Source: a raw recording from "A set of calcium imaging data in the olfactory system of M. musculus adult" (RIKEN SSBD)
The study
In vivo two-photon GCaMP imaging of sensory neuron cell bodies, their axon terminals in olfactory bulb glomeruli, and mitral/tufted cell dendrites and cell bodies. The collection compares activity during nasal airflow with activity during odors at several dilutions.

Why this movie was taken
It is one trial of many, here with an increase in nasal airflow (rates unknown); a benzaldehyde 1:2000 trial is listed alongside it. The field is olfactory bulb glomeruli; that the signal is from mitral/tufted dendrites is inferred. GCaMP variant not recorded. Artificial sniffing, one cycle per 0.6 s (inferred). Stimulus times are not recorded; onset at about 43 s is inferred from other trials, and the end is unknown. Both panels show the same 497 x 24 µm strip (0.66 µm per pixel, enlarged 3x). Top: gray fluorescence, fixed contrast. Bottom: dF/F against the mean of 36-41 s, blurred 4 µm: black no change, red +30%, yellow +80%, white +150% or more, blue -25%, cyan -50%. 265 frames, 0.106 s apart, each the mean of 3 scans, 36.0-63.9 s of a 70 s recording. No motion or bleaching correction, so drift or dimming can mimic signal changes.

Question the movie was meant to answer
Does fluorescence in the glomeruli change when nasal airflow is increased, and if so where, when and in which direction?

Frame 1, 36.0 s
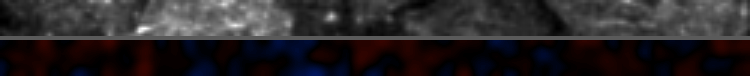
The strip crosses several olfactory bulb glomeruli, the neuropil balls where sensory axons carrying the same odorant receptor meet the apical dendritic tufts of mitral and tufted cells. Sensory terminals release glutamate, the tufts depolarize and calcium enters; GCaMP, probably in these tufts, reports that entry. Periglomerular and short-axon cells can restrain the same circuit, so a stimulus may raise calcium in one glomerulus and lower it in another.

Artificial sniffing, about one cycle per 0.6 s, draws air over the epithelium. The trial will test whether stronger airflow alters glomerular activity without an added odor. In other work many sensory neurons respond to mechanical pressure through the cAMP pathway they use for odor, but faster flow could also carry more background odor to them.

For now the tufts appear to be at resting activity. One glomerulus has strong resting fluorescence and its neighbors are dimmer, which may reflect indicator level, tuft density or focal depth as much as activity. Darker gaps, one holding bright puncta that may be dendrite cross-sections, separate them. The dF/F shows only weak patches of both signs that follow no glomerular border, as expected from noise and small fluctuations within the baseline period.

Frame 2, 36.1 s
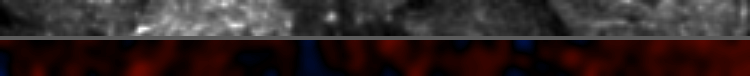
The tufts still appear to be at rest, with at most a slight, shared rise in fluorescence. Over one 0.1 s step, dF/F turns weakly positive across most of the strip, including the far glomerulus beyond the second dark gap, while a patch at the edge of the brightest glomerulus stays below baseline. The increase is well under the +30% level and stops at no glomerular border.

One possible source is the ongoing sniff cycle: each artificial inhalation could deliver a small pulse of sensory input to many glomeruli at once, and tuft calcium would then rise and fall every 0.6 s or so. A slight change in focus as the brain pulses, or ordinary noise, would look the same in a single frame. Only repetition at the sniff interval, with the same glomeruli taking part, would favor neural activity. The inferred airflow increase is still about 7 s away, so this is not evidence of a response to it.

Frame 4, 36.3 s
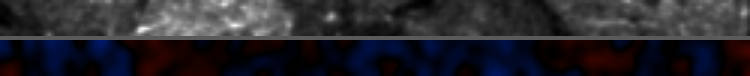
The tufts remain at rest, with no sustained calcium change in any glomerulus. The weak shared rise fades within about 0.2 s: dF/F slips about 3-4% below baseline in the dim glomeruli on either side of the brightest one, while the brightest and the near part of the far glomerulus, which had reached +6-7%, stay marginally above it. The resting fluorescence pattern is unchanged.

For a moment, the increase lined up with the near borders of the brightest and far glomeruli, which is more glomerulus-like than the earlier patches. Those two could be receiving sensory input slightly later or longer in each sniff cycle, since glomeruli differ in their receptor and therefore in their sensitivity to flow or background odor. The glomeruli that agree are not neighbors, and the resting pattern does not visibly shift sideways, so sideways motion is a poor explanation, but a small axial shift or noise could still do this once. Recurrence in the same glomeruli at about 0.6 s intervals would favor sniff-driven activity.

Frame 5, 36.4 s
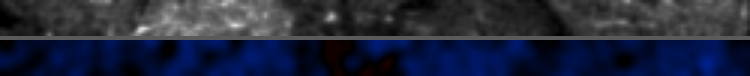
The tufts show no glomerulus-specific response. Instead, calcium signal dips briefly in nearly all the neuropil at once, by about 5-8%. The brightest and far glomeruli, marginally positive 0.1 s ago, now fall with their dimmer neighbors, so neither pair stays out of the shared fluctuation. The gap holding the bright puncta changes least, but its dF/F is also the most compressed, because the detector offset weighs most where fluorescence is low.

A shared dip is what the trough between artificial inhalations should look like, when sensory terminals release less glutamate and calcium is cleared from all the tufts together. The dip comes about 0.3 s after the rise, half of one 0.6 s sniff. A small axial shift of the brain, from heartbeat or breathing, could also dim the neuropil, although the puncta and resting pattern hold their places. One trough cannot decide this; regular recurrence, with each glomerulus keeping its own timing, would favor sniff-driven input.

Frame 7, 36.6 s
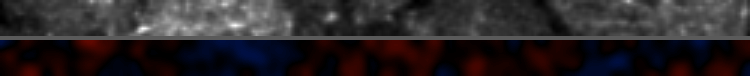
The tufts return close to resting fluorescence within about 0.2 s, so the dip was brief and not the start of suppression. Recovery is uneven: the dim glomeruli beside the brightest one recover first, while the brightest and the near part of the far glomerulus reach their lowest point, about 6-8% below baseline, one 0.1 s step later. Now only weak patches of both signs remain, with the brightest glomerulus still slightly low.

The dip was therefore less uniform than it first looked, because the glomeruli that fell last also recovered last. In other work glomeruli respond at different phases of the sniff, so receptor-specific timing of sensory input could produce such a lag. The low-to-high swing also fits one 0.6 s cycle, but one cycle proves nothing. Brain motion acting differently on bright and dim neuropil cannot be excluded, yet the resting structures hold their places and the late glomeruli are separated by an early one, which favors sniff-locked input if the same lag repeats.

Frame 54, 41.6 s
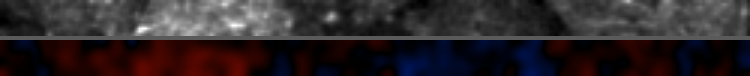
The tufts are not silent before the stimulus: their calcium rises and falls with every artificial sniff. Through the past 5 s each glomerulus pulses at a steady 0.60 s interval, by roughly 4-7% either side of baseline, with no sustained rise or suppression. The order is also fixed. The dim glomerulus on the brightest one's outer side peaks first, the dim one between the dark gaps almost with it, and the brightest and far glomeruli about 0.1 s later. At this moment the sequence is seen mid-cycle, with the first dim glomerulus already past its peak and the brightest just reaching its own. Pulse size varies from sniff to sniff, most in the far glomerulus, which reached about +12% at 41.0 s and is now near baseline.

Regular timing with a separate, repeatable phase in each glomerulus favors sniff-driven glutamate release over laser fluctuation or brain motion, and the structures do not shift with the sniff. Bulb circuits may add to the lag, because mitral and tufted timing in other work is more diverse than sensory input explains [PMC6597857]. A true airflow response must exceed these pulses.

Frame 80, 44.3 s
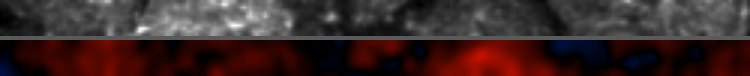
The tufts along the whole strip may be starting to respond to the airflow increase, about 1.3 s after its inferred onset. All the glomeruli climb together out of the same sniff trough within one 0.1 s step. The dim glomerulus between the puncta-bearing gap and the second dark gap gains most, about 16% on average, and reaches some +17-23% at its center, beyond any baseline pulse so far. The brightest glomerulus, its other dim neighbor and the far end each gain about 11%, but the brightest and far ones start lower and end only just above baseline. Those steps barely exceed the steepest upstrokes of the baseline pulses in these glomeruli.

Until this moment the ordinary 0.6 s pulses had continued unchanged through the inferred onset at 43 s. The rise comes where the next inhalation was due, as expected if a stronger breath of air drives more glutamate release from sensory axons, through mechanical sensitivity or background odor. The puncta hold their place, so a large focus shift is unlikely. One frame cannot separate a response from a large ordinary pulse; a real one should build.

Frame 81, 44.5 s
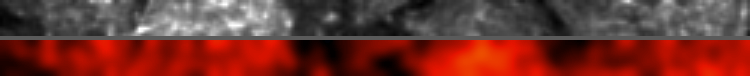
The tufts in all the glomeruli in the strip now take up calcium together, well beyond any baseline sniff pulse, which makes a response to the airflow increase likely. The dim glomerulus that gained most at 44.3 s averages +30% and passes that at its center. Its counterpart on the brightest one's other side has risen just as early, to about +20%, and the brightest and far-end tufts jump to about +22-23% in this step. The early ones are those that also led each sniff before the stimulus. Sizes differ between neighboring glomeruli, and the puncta-bearing gap gains only about 8%, so a laser-power change is a poor explanation. The second dark gap brightens about as much as the dim neuropil just beyond it, probably from out-of-focus tufts. Unchanged structures make a large focus shift unlikely.

Stronger flow probably raises glutamate release from many receptor types' axons. In other work airflow alone drives sensory axons in about half of glomeruli, with strength differing by glomerulus [PMC13116878]. Such breadth suits mechanical sensitivity, but background odor could also recruit several glomeruli. Whether the rise outlasts one sniff is not yet shown.

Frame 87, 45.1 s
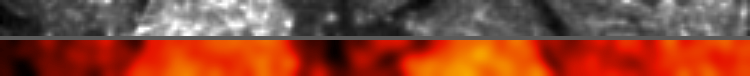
The tufts now respond in sniff-sized pulses that outlast a single cycle, which strengthens the case for a real airflow response. The first pulse peaks at about 44.6-44.7 s, with the brightest glomerulus and the far end catching up to the early leader near +40%. All the glomeruli then decline until about 44.8-44.9 s, and a second pulse begins about 0.6 s after the first. The dim leader turns upward first and reaches about +50%, while the brightest and far glomeruli follow about 0.1 s later.

The leader and the brightest glomerulus stay near +25-28% in the trough, so the second pulse starts from a raised level. Each inhalation probably triggers glutamate release before tuft calcium, or slow GCaMP, has recovered. The far glomerulus falls further, and the dim one beside the brightest falls to about +8% but rises again to nearly +18%, a smaller response that still follows each sniff. These differences follow glomerular borders with structures in place, suggesting receptor-specific drive, but mechanical and background-odor input remain indistinguishable.

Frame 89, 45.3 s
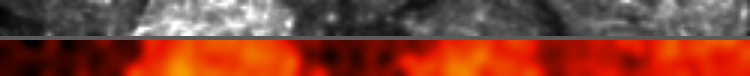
The second sniff-sized pulse is passing its peak, and the glomeruli leave it in sequence. The weakly driven dim glomerulus beside the brightest one peaks first and has already lost half its rise, to about +9% by 45.3 s. The early leader starts down from about +50% at 45.1-45.2 s to roughly +40%. The brightest glomerulus is still filling at 45.2 s, when it reaches about +50%, and has declined only to +44%, so it now slightly exceeds the leader. Its lag at the onset therefore persists through the peak.

Sensory axons of different receptor types probably release glutamate at different phases of each inhalation. The same order in the small pulses before the stimulus suggests that it belongs to the glomeruli and is not made by the stronger flow. Slower calcium clearance, or more indicator buffering calcium in the brightest tufts, could also delay their peak.

Beyond the second dark gap, the brighter neuropil at the far end rises to about +44% at 45.2 s and eases afterward, while the dimmer neuropil nearer the gap stays near +30%. That stretch may hold two glomeruli rather than the single one I described. Structures stay in place, so motion is an unlikely cause.

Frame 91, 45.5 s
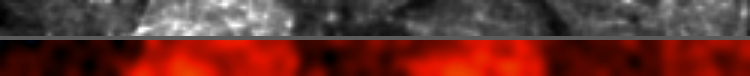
The second pulse is now draining out of the tufts, but unevenly. Most of the decline comes in the first 0.1 s. The brightest glomerulus and the early leader drop together from about +40-45% to about +30%, then nearly level off at +26-28%. Beyond the second dark gap, the far-end neuropil loses about half its rise, ending below +20%, and the dimmer stretch nearer the gap falls to about +9%. The weakly driven glomerulus is at about +5%.

The fast fall at the far end suggests that slow GCaMP alone does not hold up the other two. Their sensory axons probably release glutamate for longer in each cycle, or their tufts clear calcium more slowly. Because the brightest glomerulus now falls in step with the leader, slower clearance there is a less convincing explanation for its late peak than later input.

This is about one sniff after the 44.9 s trough, and both return to the same level as then. The raised floor is therefore holding, without building up from the first sniff to the second.

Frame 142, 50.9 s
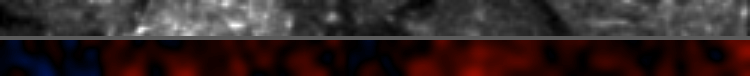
The tufts lose most of their raised level soon after the response peaks, though they still pulse with each sniff. The floor between pulses in the brightest glomerulus and the early leader falls steeply from about 46 to 47.3 s, from +20-30% to below +10%. From about 48.5 to 50.9 s the decline stops, and both pulse between roughly 0-7% and +15-22%, around a mean still about 10% above the pre-stimulus level. Sensory neurons may have adapted, or local inhibition may now limit glutamate release. Weaker airflow is also possible, but a complete end to the stimulus would not readily explain the remaining elevation. This fast recovery also suggests that continuing input, more than slow clearance or GCaMP, had sustained the plateau.

The far-end neuropil is now the strongest at the 50.6 s peak, reaching nearly +30%, a swing about half again as large as before the airflow increase. The dim glomerulus beside the brightest lost its rise by about 47 s and dipped below baseline, but now pulses again to about +9%. Bleaching alone would not abolish the plateau while leaving large pulses at the far end.

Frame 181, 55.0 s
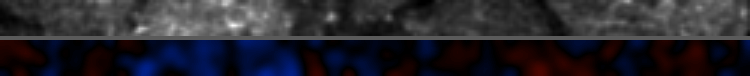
The brightest glomerulus loses the rest of its raised level abruptly, while its neighbors keep theirs. Its tufts still peak near +20% at 51.9 s, but between about 52.1 and 52.7 s they drop, and from then on they pulse evenly around the pre-stimulus mean. At 54.5-55.0 s they run from about -5% to only +9% and back to about -6%. The pulses themselves are as large as before the airflow increase, so the tufts still follow each sniff; what has gone is the added response. They still peak later than the early leader, which, with the far-end neuropil, reaches about +20% at 54.7-54.8 s and ends near baseline. The dim glomerulus beside the brightest now peaks near +12%, having grown slowly since about 50 s.

The sensory axons of the brightest glomerulus may have adapted, or periglomerular inhibition may have caught up with the excitation. A loss confined to one glomerulus argues against uniform loss of drive or an end to the airflow, at least as the whole explanation. Structures remain in place to within a fraction of a micrometer, so drift is an unlikely cause. Whether the airflow is still elevated remains unknown.

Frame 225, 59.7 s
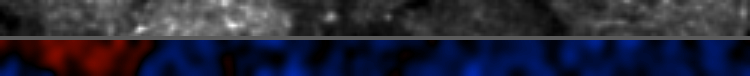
Most tufts fall together from a raised to a lowered calcium level, the main change of this stretch. The early leader and the brightest glomerulus begin to drop at about 56.7 s, and the far-end neuropil follows after a last positive pulse at 57.1 s. By 57.5-58.2 s their means lie 8-12% below baseline. The 0.6 s pulses continue around the lower mean, somewhat smaller, with troughs near -12 to -17% at 59.2 s and peaks only just below baseline, so sniff-timed input persists. The dim glomerulus beside the brightest dips briefly and then rises to its highest level since the first seconds of the response, about +15% at the 59.6 s peak and still +3-4% in the trough.

A near-simultaneous fall suits the end of the stronger airflow, with an undershoot from adapted sensory axons or lingering periglomerular and short-axon inhibition. In other work some mitral and tufted cells are suppressed by clean-air inhalation alone [PMC6597857]. The dim glomerulus may be released from inhibition. Uniform bleaching would not spare it, but the field starts to drift sideways at about this time, by somewhat over half a micrometer, so a focus change could deepen the decrease.

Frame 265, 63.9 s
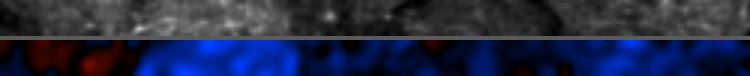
The tufts keep to the lowered state reached after 57 s, deepest in the brightest and far glomeruli, and no glomerulus recovers steadily. The brightest runs at a mean of about -11 to -15%, with troughs of -16 to -21%, and at 63.4-63.9 s moves only between about -12 and -17%. The early leader returns almost to baseline at about 60-61 s, sinks again to about -13% at the 62.2 and 62.8 s troughs, and touches baseline at the 63.7 s peak. The far neuropil sinks to -14 to -19% at 62.8 s, and its rise toward baseline at 63.7 s is one sniff pulse, not a recovery. The dim neighbor still peaks near +10% but returns to baseline between pulses.

Persistent local inhibition or weaker sensory release could lower tonically active glomeruli. The field has now slid about a micrometer and its fine pattern has altered, most in the brightest glomerulus and its dim neighbor, so focal drift could contribute to both.

Across the movie, sniff pulses run throughout; most glomeruli rise at 44.3-44.5 s, decay within about 3 s to a small elevation, then fall below baseline near 57 s. Without the airflow end time or an unstimulated trial, I cannot tell an off-response from adaptation or drift.

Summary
Each glomerulus pools sensory axons carrying one receptor type onto mitral/tufted tufts. Glutamate release at each sniff brings calcium into the tufts, and local interneurons can restrain it. From 36 to 44 s every glomerulus already pulsed at 0.60 s intervals, by about 4-7% either side of baseline, each with its own phase. At 44.3-44.5 s the tufts along the whole strip rose together out of one sniff trough, most in the dim glomerulus between the two dark gaps. This leader and the brightest glomerulus reached about +50% at 45.1-45.2 s, the brightest slightly later. The plateau fell steeply from about 46 to 47.3 s to a small elevation of about 10% carrying the sniff pulses. The brightest glomerulus lost its share abruptly near 52.5 s. At 56.7-57.5 s the leader, the brightest and the far glomeruli dropped below baseline. They stayed low to the end, the leader least steadily, still pulsing with each sniff. The dim neighbor of the brightest peaked near +15% at 59.6 s and +10% at 63.7 s.

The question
Yes for a change, with its cause only inferred. Fluorescence rises in all glomeruli from 44.3-44.5 s, most in the early leader and the brightest glomerulus (44.5-46.5 s). The far-end neuropil is strongest at 50.6 s. The rise far exceeds the baseline sniff pulses, differs between neighboring glomeruli and comes while structures hold their place, so neural activity is the best reading. Because detector offset is not subtracted, the leader's and other dim regions' changes are probably understated. Direction reverses from about 56.7 s, most lastingly in the brightest and far glomeruli. A near-simultaneous fall favors airflow ending near then, but stimulus times are unrecorded. The field also drifts sideways by about a micrometer from then on, so focus could contribute. In the benzaldehyde trial of the same strip, the far glomeruli end slightly above baseline, which argues against routine bleaching as the cause here. One trial cannot separate mechanical drive from background odor.

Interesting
1. The plateau lasts only 2-3 s, yet a small elevation persists for about 9-10 s more in most glomeruli. Sensory adaptation or growing presynaptic inhibition could remove the sustained part. The sniff pulses themselves precede the stimulus and outlast it. The pattern is clear here, the cause unknown. Image axon terminals and tufts together, with and without GABA-B blockade.

2. The brightest glomerulus falls below baseline while its dim neighbor is raised. Lateral inhibition, or loss of tonic drive to the brightest, could do this. Confidence is moderate to low, because the fine pattern of both glomeruli alters as the field drifts. Repeat with a calcium-insensitive reference label and no-stimulus trials, then silence short-axon cells.

3. The leader runs about 0.04-0.08 s ahead of the brightest glomerulus, and the dim neighbor by nearly 0.1 s, before, during and after the response. The order therefore belongs to the glomeruli and not to the stronger flow. Receptor-specific input timing or bulb circuits could set it. Confidence in the order is high, in the cause moderate. Use faster imaging aligned to recorded airflow, and compare wild-type mice with mice lacking olfactory cAMP signaling (CNGA2), which would also test whether the response needs this pathway.

